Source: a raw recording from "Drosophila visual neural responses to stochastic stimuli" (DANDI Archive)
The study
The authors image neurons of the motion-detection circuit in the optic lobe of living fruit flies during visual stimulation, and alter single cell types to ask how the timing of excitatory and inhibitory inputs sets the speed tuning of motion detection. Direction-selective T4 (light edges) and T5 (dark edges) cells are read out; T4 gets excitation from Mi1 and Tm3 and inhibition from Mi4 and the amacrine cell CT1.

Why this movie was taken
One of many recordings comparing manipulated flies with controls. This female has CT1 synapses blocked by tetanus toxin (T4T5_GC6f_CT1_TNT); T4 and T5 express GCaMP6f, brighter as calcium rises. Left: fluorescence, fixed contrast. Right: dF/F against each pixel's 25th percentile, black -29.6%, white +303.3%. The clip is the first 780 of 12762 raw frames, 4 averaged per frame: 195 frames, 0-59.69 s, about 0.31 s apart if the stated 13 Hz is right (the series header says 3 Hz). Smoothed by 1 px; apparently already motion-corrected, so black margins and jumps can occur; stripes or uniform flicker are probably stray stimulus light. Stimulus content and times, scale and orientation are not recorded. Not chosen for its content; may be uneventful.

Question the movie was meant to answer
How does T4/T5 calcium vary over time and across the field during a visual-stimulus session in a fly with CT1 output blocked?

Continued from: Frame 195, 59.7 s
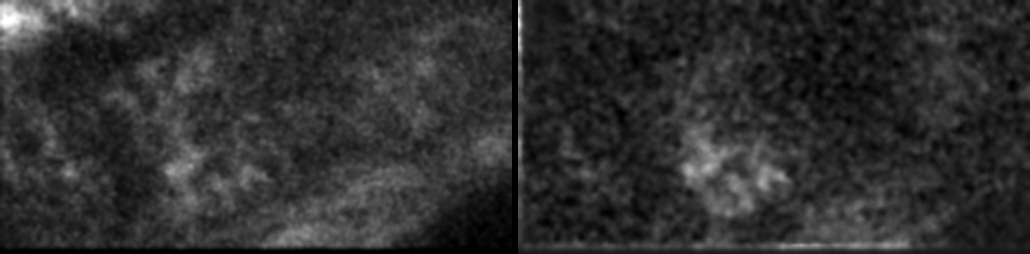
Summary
T4 and T5 compute direction by comparing excitation and inhibition arriving from neighbouring points in space. CT1 normally supplies part of that inhibition. With its release blocked, T4 keeps Mi4 and other inhibition, while T5 loses the inhibitory cell usually listed among its main dendritic inputs (PMC12548851).

From baseline at 0 s, a broad, scattered rise crossed to the other side of the field at 0.6–1.5 s. Smaller groups then responded: a knobbly cluster at 5.8 s, a ring with a plateau at about 9.5–12 s, a knob and stalk at 13.5 s, and a set of knobs at 16.9 s. Two separated groups were active together by 23.1 s, and neighbouring groups took over in order from 24.6 to 29.8 s. Activity was strongest at 33.2 s and widest at 34.2 s, when about a quarter of the field responded, and near-silence followed at 36.9 s. Sparser responses came at 43.4, 45.5, 48.0, 50.8, 56.0, 57.8 and 59.7 s. Most stayed above half their peak for about one to two seconds. Several groups were recruited again in nearly the same pattern, such as the 5.8 s cluster at 22.5 s and the 16.9 s set at 23.4 s, as expected of cells with fixed receptive fields.

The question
The movie answers the descriptive question partly. With CT1 output blocked, T4/T5 calcium varies as mostly local, brief events that move among recurring groups of processes. The frames at 13.5, 32.3, 35.1 and 59.7 s show different groups active; those at 3–5 and 36.9 s show near-quiet tissue. Because dF/F is measured against each pixel's own baseline, a constantly raised resting calcium would be hidden.

The timing is at least partly visual. In four other flies, including two genetic controls and one with CT1 blocked, most activity falls in shared bouts near 9–14, 23–27, 32–36 and 45–48 s. In three of these the stray background light steps up or down at about these times. This fly's activity follows the shared pattern better than any time-shifted version of it (r = 0.45; at most 0.24 when shifted). One further, noisier CT1-blocked recording did not follow it. The controls also show brief, local events, so this style of activity is not itself a sign of CT1 block. Without stimulus direction, layer identity and matched controls, an effect on direction or speed tuning cannot be judged.

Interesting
1. This fly also responds when the four flies above are mostly quiet, at about 5.8, 16.9 and 20.3 s. Spontaneous activity, different receptive fields or weaker inhibition could cause this. The other clear CT1-blocked recording is quiet then, so confidence in a CT1 effect is low. Test: repeat the stimulus, record in darkness, and compare several flies per genotype.

2. Response duration differs between processes. The ring held for about two seconds and the margin cluster at 50.5–52.0 s almost as long, while the 48.0 s group was gone within about a second. A flank knob at 23.7–24.6 s and another at 56.0–57.2 s outlasted their neighbours. Drive or residual inhibition may differ between cells or compartments. The difference is fairly certain, its cause is not. Test: repeat identical edges at each location in CT1-blocked and control flies.

3. Groups shift in different directions: roughly apart at 23.4–24.6 s, in sequence at 24.6–29.8 s. The shared light steps make ON and OFF edges reaching T4 and T5 in alternation a plausible stimulus, so the bouts could belong to different cell types and layers. Confidence is low to moderate. Test: map ON and OFF receptive fields and preferred directions for each recurring group.

